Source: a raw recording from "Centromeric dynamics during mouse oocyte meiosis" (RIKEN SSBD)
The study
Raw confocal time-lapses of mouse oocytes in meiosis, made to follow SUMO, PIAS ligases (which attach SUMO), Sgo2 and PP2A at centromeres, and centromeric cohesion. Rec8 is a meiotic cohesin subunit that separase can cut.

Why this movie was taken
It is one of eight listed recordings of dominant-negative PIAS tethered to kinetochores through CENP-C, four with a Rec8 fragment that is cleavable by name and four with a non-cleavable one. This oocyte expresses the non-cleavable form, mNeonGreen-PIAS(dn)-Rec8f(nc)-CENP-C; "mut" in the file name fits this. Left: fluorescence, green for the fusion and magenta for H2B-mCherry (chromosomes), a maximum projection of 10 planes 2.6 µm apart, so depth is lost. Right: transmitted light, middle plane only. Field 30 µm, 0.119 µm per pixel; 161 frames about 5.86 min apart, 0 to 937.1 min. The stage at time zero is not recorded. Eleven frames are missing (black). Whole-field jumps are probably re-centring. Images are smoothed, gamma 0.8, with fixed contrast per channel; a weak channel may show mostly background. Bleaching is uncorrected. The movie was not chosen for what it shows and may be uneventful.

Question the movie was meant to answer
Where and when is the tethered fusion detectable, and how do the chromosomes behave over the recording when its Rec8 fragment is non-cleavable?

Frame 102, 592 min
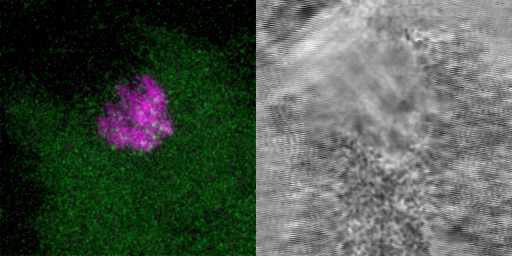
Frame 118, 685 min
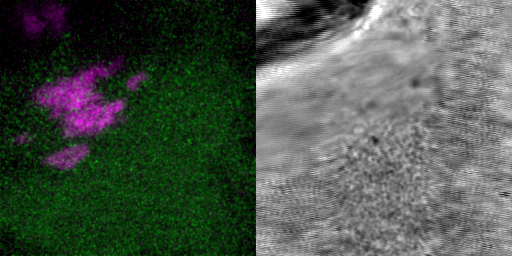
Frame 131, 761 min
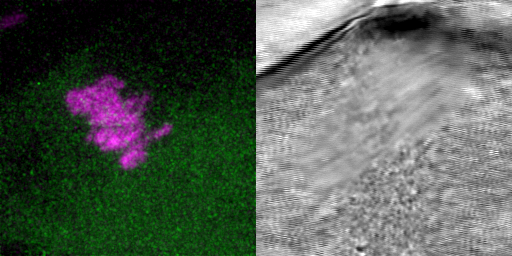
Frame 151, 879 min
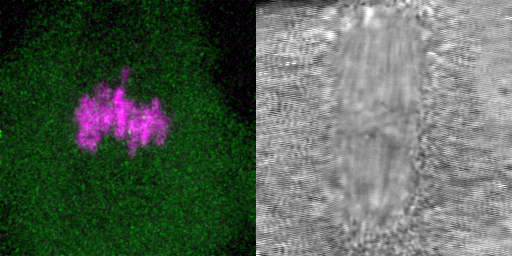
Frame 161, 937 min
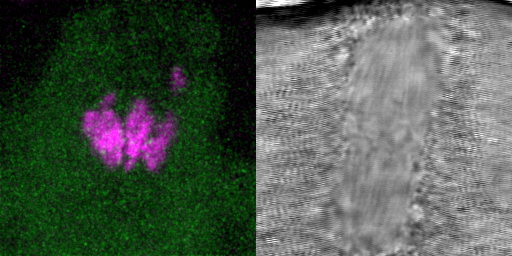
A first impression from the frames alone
The meiosis II array repeatedly loses and regains small chromosome bodies. Seen: after the bipolar array forms, small bodies stand clear of the band on the side away from the cortex (about 785-808 min and 920-925 min) and on the cortical side (820-937 min, two at once near 908 min). Established: sister pairs need pericentromeric cohesion to biorient stably, and SUMO pathways influence centromeric cohesion and Aurora B/C error correction. Inference: either sister pairs have unstable attachments, or some chromatids have lost their sisters. Earlier notes report the same behaviour in one other non-cleavable oocyte and rarely in cleavable ones, so PIAS(dn) held at kinetochores through anaphase I may leave a lasting defect. Few oocytes support this.

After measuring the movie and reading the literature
Egg's chromosome band sheds half-chromosome-sized pieces
In one of three mouse eggs examined that carry a SUMO-blocking protein held at chromosome attachment sites by a supposedly uncuttable link, small pieces, mostly too small to be whole sister pairs, stand clear of the second-division chromosome band in 18 of 24 frames, most simply because some sister chromatids have come apart early.

The tests that would settle this cannot be run here: kinetochores per stray body, spreads, raw z-planes, uninjected controls. And one result goes against a general claim: of three non-cleavable oocytes examined, only this one clearly shows the behaviour. L12, same construct, shows none in 28 time-matched frames; L25 is viewed too obliquely to score.

Within this oocyte the observation is firm. After anaphase I at about 562 min, the second spindle becomes bipolar but the band is never clean. From 773 to 937 min a small H2B body stands apart in 18 of 24 usable frames, or 15-19 as the threshold varies, toward both poles and sometimes two at once. It does not die away (7 of 11 frames, then 11 of 13). 'Loses and regains' stays an inference, because bodies cannot be followed between frames.

The first reader offered unstable pairs or lost sisters. Size favours the second. Twenty pairs would hold about 5% of the chromatin each. Of 24 bodies, 22 hold 3.5% or less (median 2.1%), while separate bodies in early meiosis II of four other oocytes have medians of 5.2-7.1%. Two bodies (frames 136 and 143) reach 4-6%, so some whole pairs may also stray. The projection cannot create separate bodies, but it limits sizing both ways: overlap in the band inflates a body's share, and planes 2.6 µm apart can under-read a small one. The small bodies are indeed dim. It can also hide bodies in front of an end-on band, so absence in L12 is only trusted in its side-on frames.

Cleavable oocytes at about the same age show 0 of 81 frames at the same setting, and 6 of 81 at the strictest. The difference points the right way, but with three oocytes per group and one clear case it supports no statement about the construct.

The likely cause is what the experiment tests. A tether that separase cannot cut would keep dominant-negative PIAS at centromeres after anaphase I; PMC12436617 states, citing Ding et al. 2018, that PIAS and SUMO maintain pericentromeric cohesin after that point. I could not open Ding et al., so whether these excursions are shown is unknown. The nearest opened paper, PMC12618256, shows single chromatids scattering live on metaphase II spindles of mouse eggs losing REC8. Little is left as new.

Verdict: a real behaviour in one oocyte, best read as early sister separation (about 70%); PIAS as its cause is plausible but untested. One kinetochore per stray body would confirm the reading; two would overturn it.

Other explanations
1. Intact sister pairs with unstable attachments. For: pair-sized bodies at frames 136 and perhaps 143; dim bodies may be under-measured between planes. Against: 22 of 24 are too small, in area as well as intensity. About 17%; may coexist.
2. Delayed but normal band formation. For: L26 divides late (about 562 min). Against: at matched age four side-on oocytes show 0/109 frames at the same setting, and bodies are not rarer in the second half. About 5%.
3. Light damage, over-expression or poor oocyte health causing cohesion loss or misalignment. Not tested. Green background is the highest of the movies, but contrast is per movie. It would compete with PIAS as the cause rather than with the reading of single chromatids.
4. Chromosome fragments made in anaphase I. Small bodies as early as frames 117-118 fit this too. Against: frame 97 shows two compact groups with no bridge seen, though projection could hide one. About 5%.
5. Polar-body chromatin or debris. Polar-body signal is at the upper edge in frames 118-132; late bodies lie inside the spindle. Under 3%.

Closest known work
Nearest opened: PMC12618256 (passages). Live H2B imaging of mouse eggs after REC8 degradation, with up to four single chromatids per egg scattered on the metaphase II spindle, also when REC8 is removed in meiosis I. Same live behaviour; cause differs. Left as new here: only the link to kinetochore-held PIAS(dn), which is the source study's own question.
PMC12436617 (opened, passages): reports the SUMO/PIAS conclusion of Ding 2018 and says targets are unknown; itself shows single chromatids when cyclin B1-dependent separase inhibition is absent.
Ding et al. 2018: no PMC text found, not opened.
PMC7617652 (opened, passages): single chromatids in metaphase II human oocytes with SGO2 bridge loss; same end state, not SUMO.
PMC11496499 (opened, passages): Aurora B SUMO-site mutants misalign chromosomes in mouse oocytes; different perturbation.
PMC8629431 (opened, passages): centromeric REC8 cleavage by separase and the switch to biorientation; no PIAS.
PMC8094117 (abstract only): yeast SUMO stabilises biorientation through shugoshin; relevant to rival 1.

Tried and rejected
End-on body counts: L12 median 20, L25 median 26. Suggests separated sisters in L25, but a tilted view shows both sisters of one pair, so not used.
L25 detached-body counts at threshold 0.8 (22/27) reflect splitting of an end-on array.
My first draft said projection probably overestimates body size. That was one-sided: overlap in the band inflates the fraction, but 2.6 µm plane spacing can under-read a small body. Corrected.
The draft's statement that other oocytes congress within 1-2 h was unmeasured; replaced by the time-matched test.
Kinetochore counting on green foci: too weak late on.
Opening L18: refused.

